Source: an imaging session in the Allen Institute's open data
# Cells that answer after the picture has gone, and presumed dendrites that favour a change

In this patch of mouse primary visual cortex, much of the response to a picture comes when the picture is no longer there. Of 19 excitatory neurons that clearly preferred one of eight familiar photographs, 11 became active only after it had left the screen. Between them they kept its identity partly readable across the half second of blank before the next one.

Yet the mouse's job was to notice when the photograph changed, and most of these cell bodies made little of that. Changes stood out more in the surrounding mesh of axons and dendrites, the neuropil, and in seven thin structures that look like dendrites passing through the imaged plane. These seven all but ignored changes to two of the photographs, the two that the mouse most often missed.

## The circuit and the experiment

Excitatory neurons in layer 2/3 of primary visual cortex receive visual input largely by way of layer 4 and pass it on to other cortical areas. Local inhibition keeps their firing sparse. The same layer is crossed by the apical dendrites of deeper pyramidal neurons, on their way to the cortical surface.

The recording is one two-photon plane, 175 µm deep, imaged 31 times a second for 75 minutes in a five-month-old male mouse. Its excitatory neurons made the calcium indicator GCaMP6f, which brightens when a cell fires. Responses are given as percentage increases over resting fluorescence. The plane yielded 50 outlines, which favour active cells: 43 presumed cell bodies and the seven presumed dendrites.

For an hour a photograph flashed for 250 ms, followed by 500 ms of grey, over and over. Every so often a different photograph took over, and licking at that moment earned water. About 3% of flashes were left out. Five minutes of grey screen came before and after the task, and a 30-second film, shown ten times, ended the session.

The mouse knew these images from 23 earlier sessions. It reported 121 of 229 changes (53%; five more came with free water), licked on 8 of 32 sham changes, and often licked too early. It ran for 92% of the hour, at a median 27 cm/s, and stopped mainly around licking. All measurements below come from this one animal on this one day.

## 1. Most selective cells fire in the gap between images

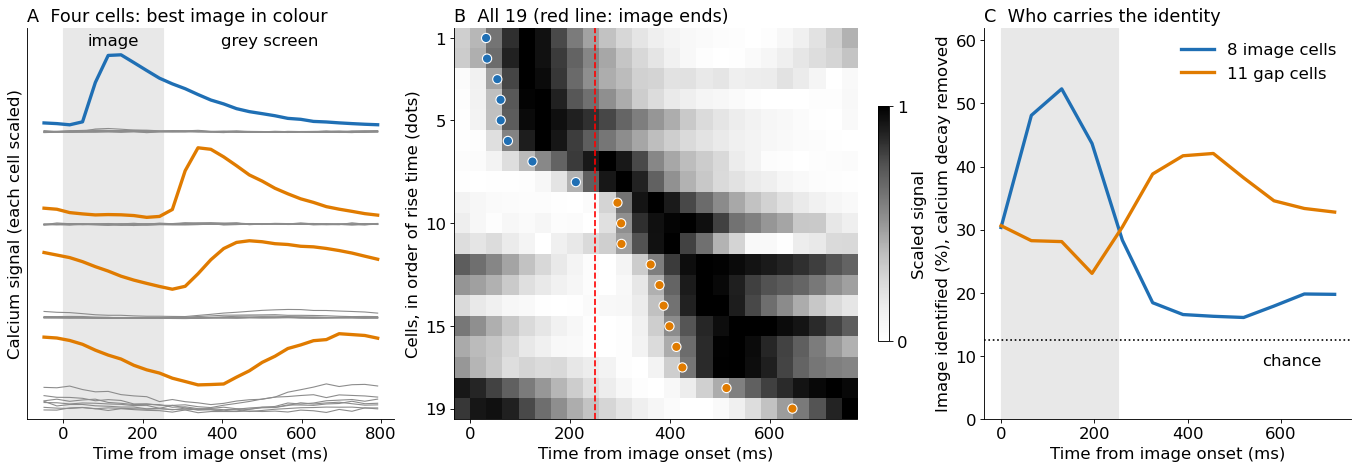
Most of the 19 selective cells were narrowly tuned. In the median cell, the second-best image drew only 17% of the best response. What set them apart from each other was timing (panels A and B). Eight, here called image cells, reached half their response while the picture was showing, six of them within 80 ms of its onset. The other eleven, the gap cells, did so between 295 and 646 ms, when the screen was already grey. Each cell kept to its own moment, typically within 7 ms between separate halves of the trials.

The gap cells came in waves. Three rose about 50 ms after the picture vanished, as promptly as image cells answer its arrival. Six followed 110 to 175 ms after it vanished, and two more at about 265 and 395 ms. The late ones were still bright when the next flash came, and dimmed during it.

The image's identity therefore passed from one group to the other (panel C). With the slow decay of the calcium signal discounted, the image cells identified which of eight pictures was showing on 52% of repeated flashes at 130 ms, against 12.5% by chance. By 455 ms they had fallen to 16%, while the gap cells had risen to 42%. Just before the next flash the gap cells still gave 33%. After a picture's first flash, with no carry-over from earlier showings, they gave only about 23%.

A clock error cannot produce this, because early and late cells were recorded side by side. Nor is it glow from the neuropil. In nine gap cells the response was at least nine times that of their surroundings. And nine of the eleven needed a real picture; the other two also climbed when a flash was omitted (section 5).

Responses to image offset have been noted in this task before (Garrett and colleagues, eLife, 2020). Here late responses were the majority. The three prompt cells probably see the return to grey as a contrast step in its own right. The later ones may be rebounding from inhibition, or following an afterimage in the retina. Because every flash lasted the same time, a response to offset cannot be told apart from a very slow response to onset. Nothing here shows that the mouse used this trace as a memory.

## 2. Presumed dendrites and the neuropil favour the change

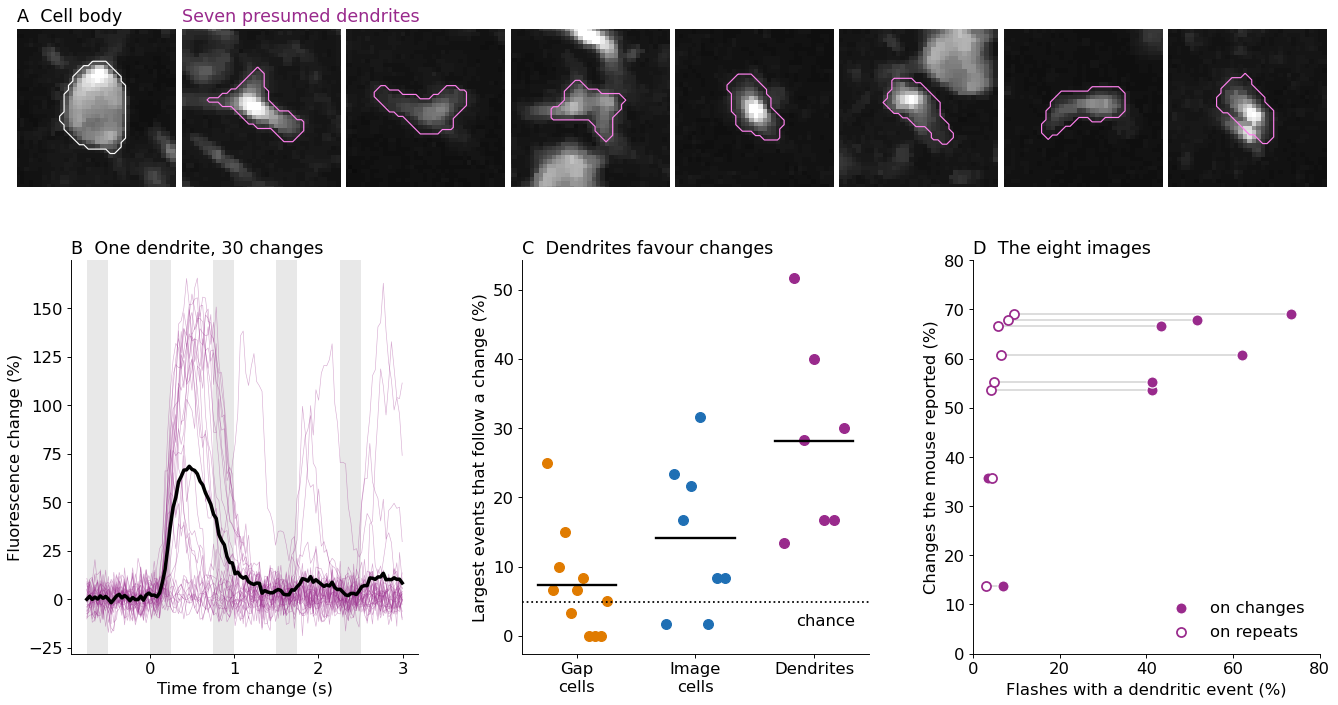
Seven outlines enclosed small, bright, elongated or branching shapes, unlike the rounded cell bodies (panel A). They were quiet most of the time and then produced large events, typically doubling their fluorescence for about 0.4 s. One of them fired on 19 of 30 changes to its preferred image, and seldom on the repeats that followed (panel B).

At least one of the seven produced an event, meaning a rise of more than 50%, on 40% of image changes. The figure was 6% for repeated flashes and 1% for omitted ones. Each dendrite was 3 to 11 times more likely to fire on a change than on a repeat, and together they were 8 times more likely. For the 19 selective cell bodies together that factor was only 1.2.

Changes made up 5% of flashes. They accounted for 10% of the 60 largest events in the average selective cell body and 28% in the average dendrite (panel C; p = 0.005), although several cell bodies lay within the dendrites' range. Nor was the preference confined to these seven. The neuropil answered a change about three times as strongly as a repeat, and told the two apart more reliably than the dendrites did.

The dendritic events appear to be visual. In the five most active dendrites they came 150 to 260 ms after the change, well before the typical lick at 530 ms. They occurred on changes the mouse missed. Licking without a change did not bring them on: they appeared on 4.8% of late repeats whether or not the mouse began to lick. Each dendrite had its own preferred images and fired almost independently of the others (correlations up to about 0.1), which argues against a shared jolt of the tissue.

In layer 5 neurons of mouse visual cortex, calcium events that spread through the apical dendrite can be triggered by high-frequency bursts at the cell body or by strong input to the dendritic tuft (Francioni and colleagues, eLife, 2019). A plausible reading is that these are such dendrites, and that a fresh, unadapted input most readily drives their neurons to burst. Consistent with recovery from adaptation, the longer pause of an omission raised the event rate on the next flash from 6% to 12%. The identification rests on shape, however, judged with their activity already known. The parent cell bodies were not seen.

## 3. The hardest image was well represented, but its arrival was weakly marked

The mouse reported changes to six of the images 54 to 69% of the time. For the other two it managed only 36% and 14%.

The cortex was not blind to the hardest image. The most strongly responding cell in the plane preferred it, as did one of the strongest image cells, and the population identified it on 86% of its flashes. But these two cells answered the first flash about as strongly as later repeats. They signalled which picture was present, and hardly at all that it was new.

The dendrites matched the behaviour much better. They fired on 3 of 58 changes to the two hard images and on 91 of 176 changes to the rest. Across the eight images their event rate tracked the mouse's success with a rank correlation of 0.90 (panel D above). The difference remained on missed trials alone, 2 of 43 against 35 of 65, so licking and reward did not create it. A miss need not mean the change went unseen: on missed easy images the mouse still slowed from 35 to 14 cm/s, while on missed hard ones it ran on.

Several results limit this reading. The dendrites' much rarer events on repeats ranked the images just as well (0.95), so the match may reflect which pictures these seven happen to prefer. Among the six easier images they fired as often on misses (54%) as on hits (50%), so they did not settle whether the mouse licked. The neuropil did register changes to both hard images, and its change response followed success poorly (correlation 0.29). And eight images are few: this was the best of several measures tried, and leaving out a single dendrite could lower the correlation to 0.54.

Modelling of this task has suggested that mice rely on adaptation, through synapses that weaken with use, more than on a persistently held image (Hu and colleagues, PLoS Computational Biology, 2021). This session is compatible with that proposal. An image may be hard to report when the neurons it drives adapt too little to make its first appearance stand out.

## 4. Early cells adapt within seconds, and late cells seem to do the reverse

In the median image cell, the first flash of a preferred picture drew 1.4 times the response to later repeats. The three prompt gap cells adapted too, with ratios of 1.7 to 2.5. The eight later gap cells went the other way, with a median of 0.6. Two of them gave only about an eighth of their eventual response to the first flash and built up over the next few seconds. Overall, the later a cell fired, the less it favoured the first flash (rank correlation −0.72).

Much of this apparent build-up may come from the mouse's own behaviour. On reporting a change it braked from 33 cm/s to a standstill within a second, just when late cells would fire. Stopping, which usually came with licking, was accompanied by weaker responses in 18 of the 19 cells. The median cell fell to 45% of its running response within the same run of flashes, and the strongest gap cell to 4%.

On missed changes, when the mouse slowed less, the link between timing and adaptation weakened to −0.42. The image cells' adaptation survived that test, as did the build-up in the two extreme cells. Synaptic depression is a plausible cause of the former. Running is known to raise visual responses in this area, and the late cells probably lose that boost each time the mouse acts on what it saw.

## 5. Three cells climb when a flash fails to come

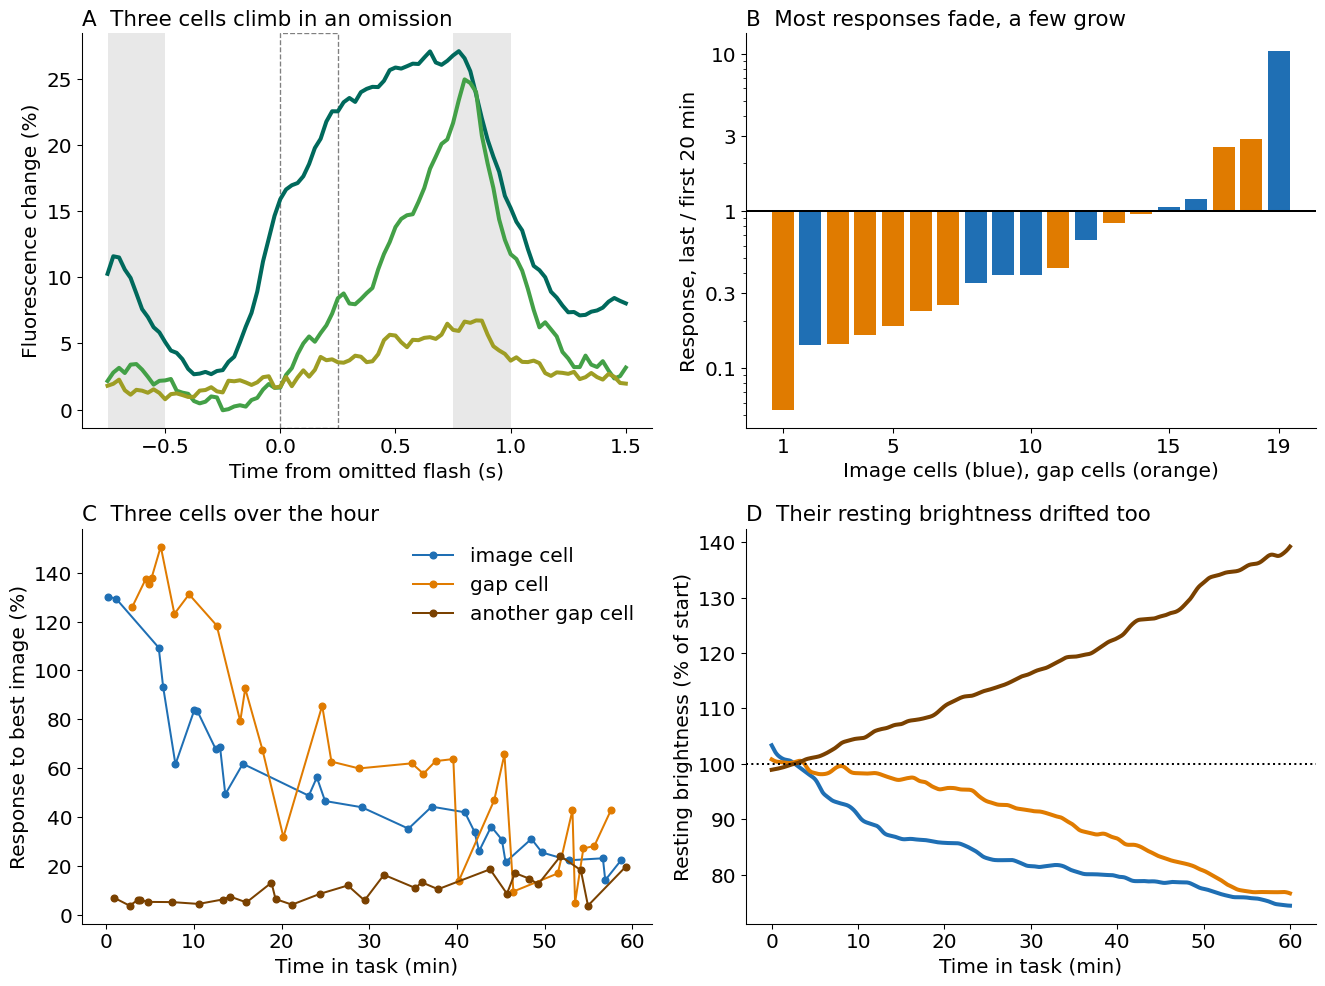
Most cells ignored the 155 omitted flashes. Three did not: two gap cells, and an image cell whose outline is small and may not be a whole cell body (panel A, where the dashed box marks the missing flash). Their fluorescence climbed through the extended grey and fell once the next picture arrived. Late in the omission it averaged 26%, 17% and 6%, compared with 8%, 1% and 2% at the same point after a real flash. Each exceeded 10% on only a fifth to a third of omissions.

This could look like a signal of violated expectation, but a simpler account fits. The strongest of the three began climbing in ordinary gaps too, and an omission merely let it continue. Unlike it, the other two were more active during the closing five minutes of grey than during the task. All three fired in the half minute after the flashes ended for good.

They behave like cells that flashes hold down and a blank screen releases. Inhibitory neurons of the VIP class ramp up in just this way between familiar images and during omissions, whereas ramping is rare in excitatory cells (Garrett and colleagues, 2020). VIP cells inhibit other inhibitory cells, so they might be releasing these three. That link is a guess, as no inhibitory neurons were recorded.

## 6. Responses fade over the hour, but the tissue also drifts

In the last 20 minutes the median selective cell gave 42% of its response in the first 20 (panel B above). Eleven cells declined significantly. Two grew nearly threefold, and one about tenfold from almost nothing. Identification of the image from the whole population fell from 84% to 68%.

The mouse also changed. Its mean speed fell from 38 to 25 cm/s and its pupil area grew by about 40%. Yet the median cell still fell to 44% when running speed was held within a similar range, and nine of the eleven declines remained with running, pupil size and gaze taken into account.

Movement of the tissue is harder to dismiss. It slid about 18 µm sideways, and cells brightened or dimmed as if the focus were shifting too. The fading cells kept a median 96% of their resting brightness, which argues against bleaching. But the two strongest lost about a quarter of theirs as their responses fell, while one growing cell brightened by over a third (panels C and D). Dendrites, which cross the plane and should tolerate a shift in depth, held up: they fired on 43%, 43% and 36% of changes in successive thirds of the hour. The mouse's success, at 46%, 75% and 43%, did not follow the cells' steady decline.

Some of the fading is probably real, because the neuropil, which should also be less sensitive to focus, lost 30% or more of its response to repeats. A slow habituation that builds during each session is one possibility. This recording cannot say how much of the cells' decline it explains.

## 7. A handful of scattered cells carry most of the recorded code

Activity was very unequally shared. Five of the 43 cell bodies produced two thirds of their large calcium transients during the task, counting rises above 30%. Twenty-three produced five or fewer in the whole hour.

From a single flash and the gap after it, all 50 outlines together identified the image 75% of the time, on trials not used to train the readout. Five randomly chosen outlines gave 28%, ten gave 43% and twenty gave 49%. The best five gave 63% and the best eight 69%. This is what narrow tuning implies: a reader needs roughly one dependable cell for each picture, and most random samples lack them.

Running, eye and brain movements together gave under 25%. The neuropil gave 81%, although it includes glow from the cells and what looks like a trace of light from the screen. With its shared brightness removed it did about as well as the cells, and the two together reached 84%. The outlined cells thus hold only part of the information in this small volume.

Cells with similar preferences were not neighbours. Pairs sharing a best image lay a median 186 µm apart, and other pairs 178 µm. Neither tuning nor response timing became more alike at shorter distances, in keeping with the intermingled layout known for mouse visual cortex. Across all 50 outlines, nearby pairs shared slightly more of their trial-to-trial fluctuation (correlation with distance −0.12), which leftover neuropil signal could explain.

## 8. Some silent cells woke for something else

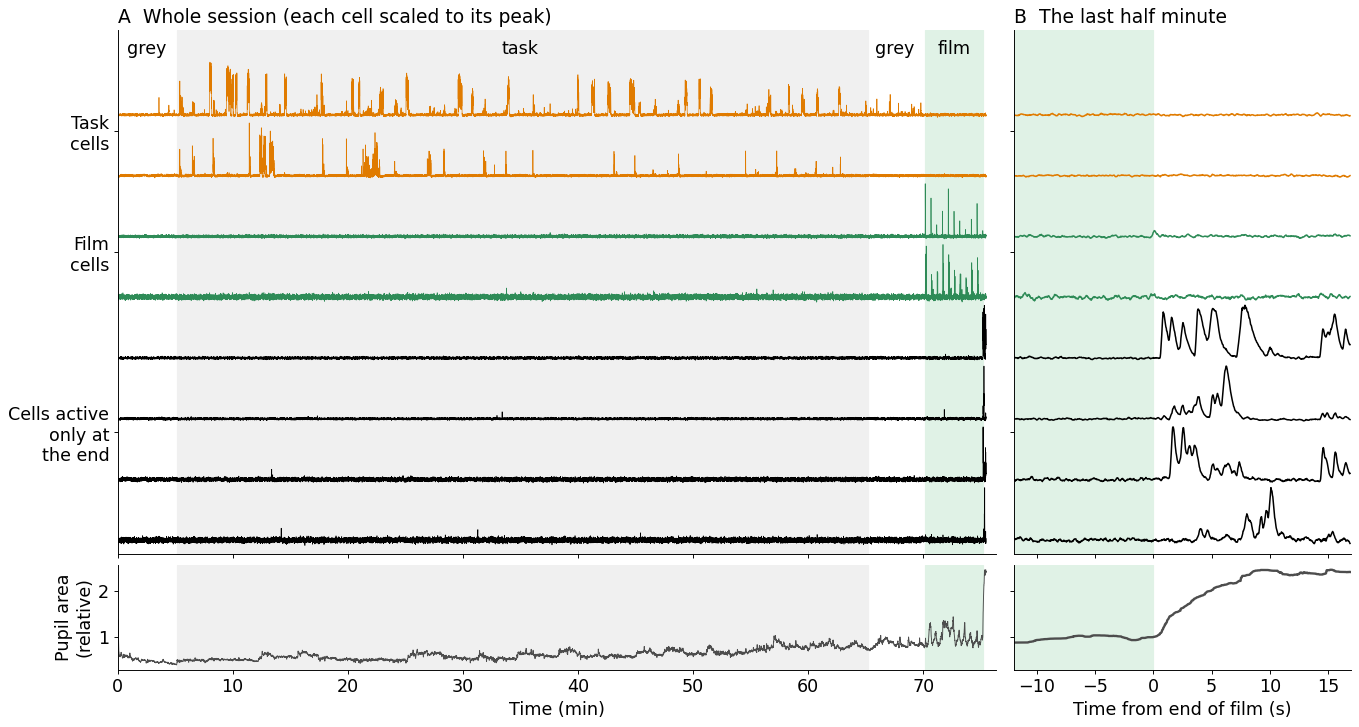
The film recruited a largely different cast (panel A). Nine outlines followed it reliably from one showing to the next, and only two of them were among the 19 selective cells. Two others had produced no large transient in the entire task, yet repeated their film responses with correlations above 0.8. Sixteen of the 19 task cells produced no large transient during the film, although many had already faded by then.

The most striking case came by accident. The microscope ran on for 17 seconds after the film ended (panel B). Four cells that had produced three large transients between them in 75 minutes now produced 32. Two reached about 270% above rest, among the largest signals of the session. The first began within 0.7 s, and each followed its own time course while the tissue showed no sideways jump.

Over the same seconds the pupil widened to 2.4 times its area, which suggests that the screen had gone dark. The screen's state was not logged, and this happened only once, so darkness cannot be separated from a surge of arousal. Either way, these neurons were fully capable of firing. Their hour of silence may reflect narrow requirements, perhaps enforced by steady inhibition, that eight photographs on a grey screen never met.

